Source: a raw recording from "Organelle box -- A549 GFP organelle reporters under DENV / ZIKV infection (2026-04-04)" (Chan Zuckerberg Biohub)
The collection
Live human lung adenocarcinoma A549 cells, each well carrying one GFP-tagged organelle marker, were imaged in 3D every 6 h on a spinning-disk confocal, uninfected or with Dengue or Zika virus. For this marker there are 18 fields per condition, in two wells each. Fields of one well may overlap and are not independent replicates.
This movie: one field of well B3, Zika virus condition. Left, GFP-tagged GOLGA2, a Golgi apparatus marker, as a maximum projection that may not span the whole cell depth; it is reduced in size and shown at gamma 0.7 with fixed contrast, and the brightest parts can saturate. Right, label-free phase of the same field, one plane, reconstructed from brightfield. Scale 0.352 µm per pixel. Five frames, at 0, 6, 12, 18 and 24 h after the first; filming began a few hours after virus was added, dose not given. No channel reports which cells are infected. Cells can move, divide or detach unseen between frames. Bleaching, drift and focus are not corrected. The field was not chosen for what it shows and may be uneventful.

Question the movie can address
Do the Golgi marker's distribution and brightness, and the cells' shape and number, change over 24 h in the Zika virus well, and how does this compare with uninfected and Dengue fields?

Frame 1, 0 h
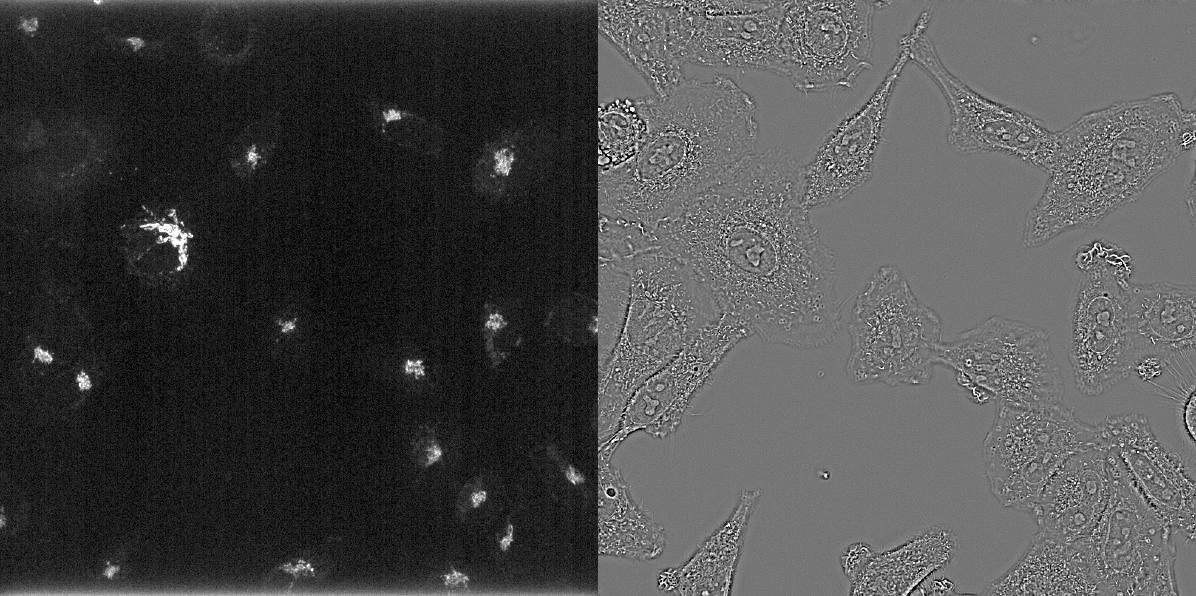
These A549 lung carcinoma cells carry GFP-tagged GOLGA2 (GM130), a matrix protein of the cis-Golgi, where cargo arrives from the ER. In interphase mammalian cells, dynein normally gathers Golgi stacks along microtubules toward the centrosome, and matrix proteins help link them into a ribbon beside the nucleus. Zika virus depends on this pathway: other work shows that it replicates on remodelled ER membranes, buds into the ER, and matures as it passes through the Golgi, where furin cleaves its prM protein. The experiment asks whether infection disperses, enlarges or dims the Golgi, and whether cells round up or are lost.

At this point, a few hours after virus was added, most cells still hold a compact Golgi: GOLGA2 forms one tight, lobed cluster per cell next to the nucleus. One very large, spread cell has a far bigger, brighter ribbon curving around its nucleus, probably scaled to its size and perhaps to polyploidy. A few cells show only faint, diffuse marker, which could reflect low expression or Golgi outside the projected depth. Most cells are flat and attached, with open space between them. A smooth rounded cell at the right edge is anchored by fine, straight retraction fibres and is probably in mitosis, so the population is still cycling; a few blebbed or granular bodies could be dying cells or debris. Nothing here identifies infected cells.

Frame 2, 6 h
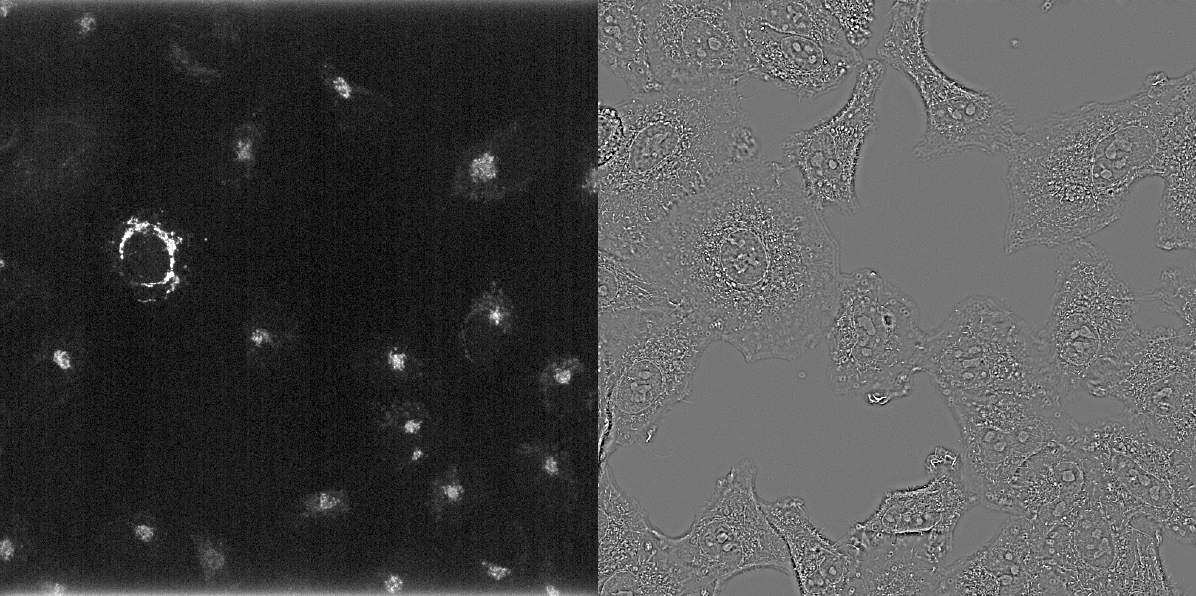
The giant cell has rearranged its Golgi most clearly: the GOLGA2 ribbon, an arc on one side of the nucleus at 0 h, now nearly encircles it, with a few separate fragments just outside. The stacks stay perinuclear, so this is redistribution rather than dispersal through the cytoplasm. They may be following a changed microtubule layout, perhaps several centrosomes if the cell is polyploid. Zika remodelling of perinuclear ER is another possibility, but one unusual cell cannot distinguish them.

Most other cells keep a compact juxtanuclear Golgi, so there is no field-wide fragmentation: as at 0 h, only about 7% of measured clusters are in three or more pieces. The faint cytoplasmic GOLGA2 haze around the clusters is no stronger than at 0 h, so the marker is not measurably leaving the Golgi. The cells remain motile and attached: the two elongated cells joined at their tips have separated, and cells have spread from about 60% to 70% of the field. No widespread rounding or loss is evident.

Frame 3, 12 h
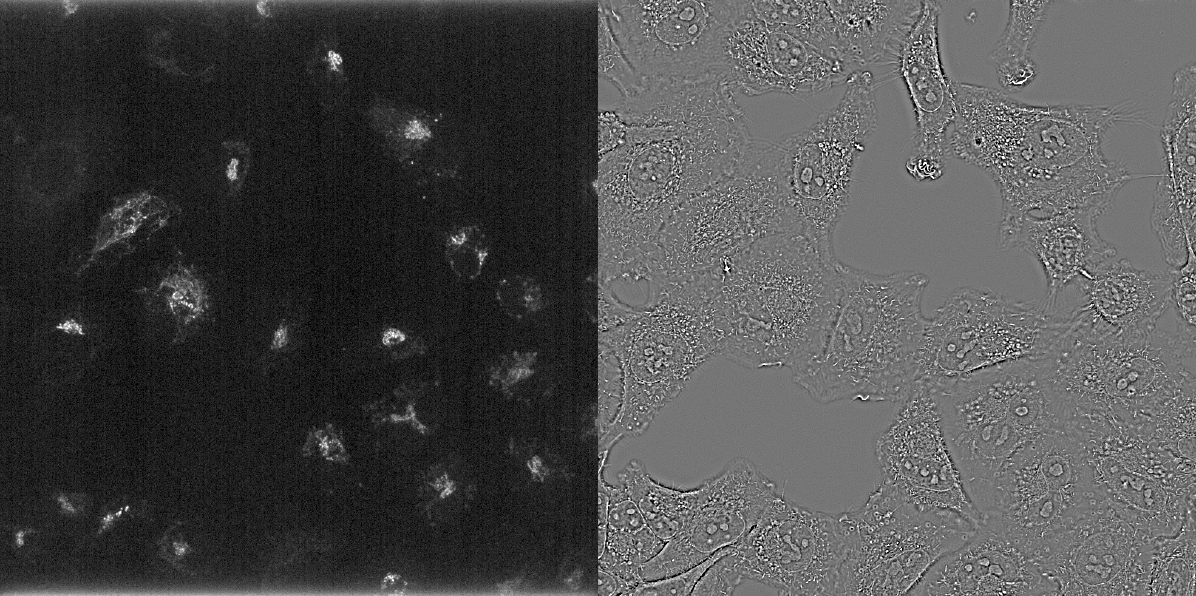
The cells are dividing, and division accounts for the clearest Golgi changes here. Two small neighbouring cells are joined by a short, bright bridge, the look of a midbody in late cytokinesis. In one, GOLGA2 forms two clusters on opposite sides of the nucleus, one beside the bridge. This is how mammalian Golgi normally returns after mitosis: one ribbon near the centrosome and a smaller one near the midbody, which later fuse [PMC4679863]. This split Golgi is therefore probably mitotic rather than viral damage.

The giant cell has probably divided too. Its single large nucleus and bright GOLGA2 ring are gone, and two adjacent cells occupy its place, each with a looser, lacy Golgi. Together the two networks hold at most about four fifths of the ring's signal, so part of their dimness is the Golgi being shared and spread. They may be rebuilding ribbons. The division itself was not captured; if correct, it makes a G2 cell an alternative to my earlier suggestion of polyploidy.

Other cells also have more open Golgi, one branched and one curled around a dark centre. About 30% of measured clusters are now in three or more pieces, against 7% at 6 h. Zika remodelling of the secretory pathway could loosen stacks this way, but so could the cell cycle, migration or a focal shift. Many clusters remain compact. Cells have spread into some of the open space, with no widespread rounding or loss.

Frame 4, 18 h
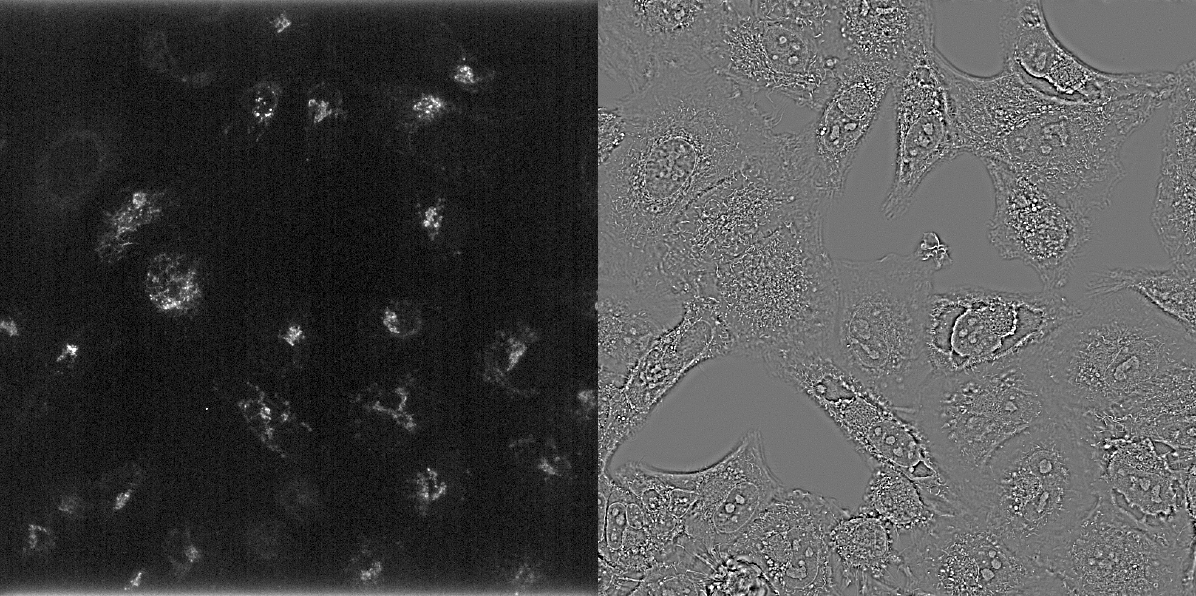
Golgi opening now persists in many cells, and their ribbons have become more beaded while staying beside the nucleus. About a third of measured clusters are in three or more pieces, as at 12 h; in two uninfected fields filmed the same way none are at this time, so the broken state is not just time in culture. In the upper field, a cell with a tight GOLGA2 bar at 12 h now probably has discrete bright puncta around its nucleus, and a neighbour's smooth cluster has become beaded. The giant cell's two probable daughters still have granular, spread Golgi; since reassembly usually takes only an hour or two after mitosis, my suggestion that they were rebuilding ribbons now looks weak. By contrast, the cell whose Golgi lay on both sides of its nucleus next to the midbody probably now has a single beaded cluster, as expected when the two post-mitotic ribbons fuse.

Several cells have also developed sharply outlined, organelle-poor clear spaces beside the nucleus, absent at 12 h. In the central cell they almost surround the nucleus and its granular cytoplasm, with GOLGA2 on the nuclear side. These look like large vacuoles. In other work, Zika infection causes ER-derived vacuoles and paraptosis-like death in several human cell types [PMC9555206], so infection could explain them, but osmotic or other stress could too. One lower-edge cell looks dense and contracted, possibly dying; most stay attached.

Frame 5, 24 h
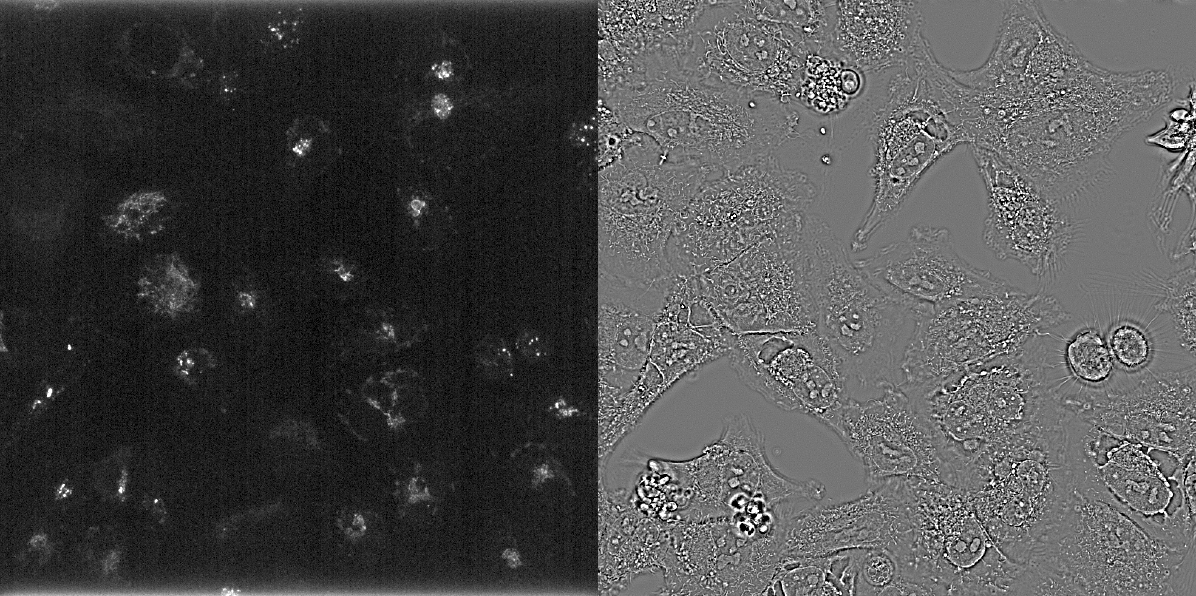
Cell death is now clear, and the remaining Golgi are dimming. Three bodies have become tight clusters of blebs, the usual look of apoptosis. One lies near where the upper cell with punctate Golgi stood at 18 h, and only a few weak GOLGA2 spots remain there, so that cell probably died. Another is probably the dense lower-edge cell. A cell at the right edge has shrunk to a spiky remnant.

Division continues alongside. Near the right edge, two rounded cells sit side by side with fine retraction fibres and scattered GOLGA2 puncta, as expected for daughters just after mitosis, so some Golgi fragmentation here is cell-cycle driven.

The median GOLGA2 cluster has lost about 30% of its signal since 18 h and about 37% since 12 h. In two uninfected fields the 12 to 24 h loss is only about 5%, so bleaching alone is unlikely to explain it; smaller or broken Golgi, lower GOLGA2 or changed cell depth could. The giant cell's probable daughters have finer, dimmer, still-spread Golgi.

Clear spaces and Golgi opening follow separate courses. A cell whose Golgi was already branched at 12 h has only now gained an outlined clear rim. The central cell has lost its clear spaces, so they can close; a cell near the right edge has enlarged its spaces while keeping a fairly compact Golgi, with faint GOLGA2 along the rim. Many Golgi remain compact. Late Zika infection fits this uneven decline, but no infected cell is identified.

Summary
GOLGA2 marks the cis-Golgi, which receives cargo from the ER and is normally held beside the nucleus by microtubules and dynein. Zika uses this route: in other work it buds into the ER and matures through the Golgi. At 0 h most cells held one compact Golgi cluster, and one giant cell carried a large ribbon that nearly encircled its nucleus by 6 h. By 12 h two adjacent cells had replaced it, probably its daughters, both with loose, lacy Golgi that stayed spread through 24 h. Other Golgi opened or branched from 12 h and several were beaded or punctate at 18 h, nearly all still perinuclear. One Golgi lying on both sides of its nucleus at 12 h belonged to a cell still joined to its sister by a midbody-like bridge, so that split was probably normal mitotic exit. Vacuole-like clear spaces appeared beside some nuclei at 18 h; some closed and others formed or grew by 24 h. Cells spread into open space throughout, fastest to 12 h. By 24 h three blebbed bodies and a shrunken remnant indicated death, while a rounded pair indicated recent division.

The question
This movie answers partly, and a few other fields sharpen it. Clusters in three or more pieces rose from 7% at 0 and 6 h to about 30% at 12 and 18 h, then 14% at 24 h, without general dispersal through the cytoplasm. In two uninfected fields, from different wells, this stayed at or below 7% from 12 h on. Another Zika field from this well reached 17 to 18% at 18 and 24 h, and one from the second Zika well 22 to 32% from 12 h. Median GOLGA2 signal per cluster fell about 48% over 24 h here and 52 to 54% in the other two Zika fields, against 11 and 30% in the uninfected fields, so shared bleaching is unlikely to explain it all. One Dengue field was intermediate, falling 33% with 24% of clusters broken at 24 h. Clear spaces or vacuoles and several blebbed cells were present at 24 h in all three Zika fields and the Dengue field; no comparable vacuolation and little or no blebbing were seen in the uninfected fields, which were almost confluent (97 to 98% covered, against 85% here). Net cell number was not tracked through unseen divisions and movements. These are few fields, clusters are not whole cells, and infected cells are unmarked. In other cell types, Zika and Dengue infection expand or disperse GM130-marked Golgi [PMC8648732].

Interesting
First, the giant cell's probable daughters kept spread Golgi for at least 12 h, longer than normal mitotic reassembly, whereas the cell with the midbody-like bridge probably had a single cluster within 6 h. Extra centrosomes, altered microtubules or infection could explain the persistence. The persistence is clear; lineage and cause are uncertain. Imaging every 10 minutes, with centrosome, microtubule and viral envelope staining, would test it.

Second, clear spaces and Golgi opening are separable. One cell's Golgi branched by 12 h but its clear rim appeared only at 24 h; the central cell filled with clear spaces at 18 h and lost them by 24 h, keeping one Golgi cluster. They may be transient ER swelling. My confidence is moderate; an ER marker, dsRNA staining and single-cell tracking would test it.

Third, a cell with punctate Golgi at 18 h probably died by 24 h. Fragmentation could precede apoptosis, where caspases cleave Golgi proteins in other systems. One case gives low confidence; a caspase reporter with and without inhibitor, in infected and uninfected cells, would test it.

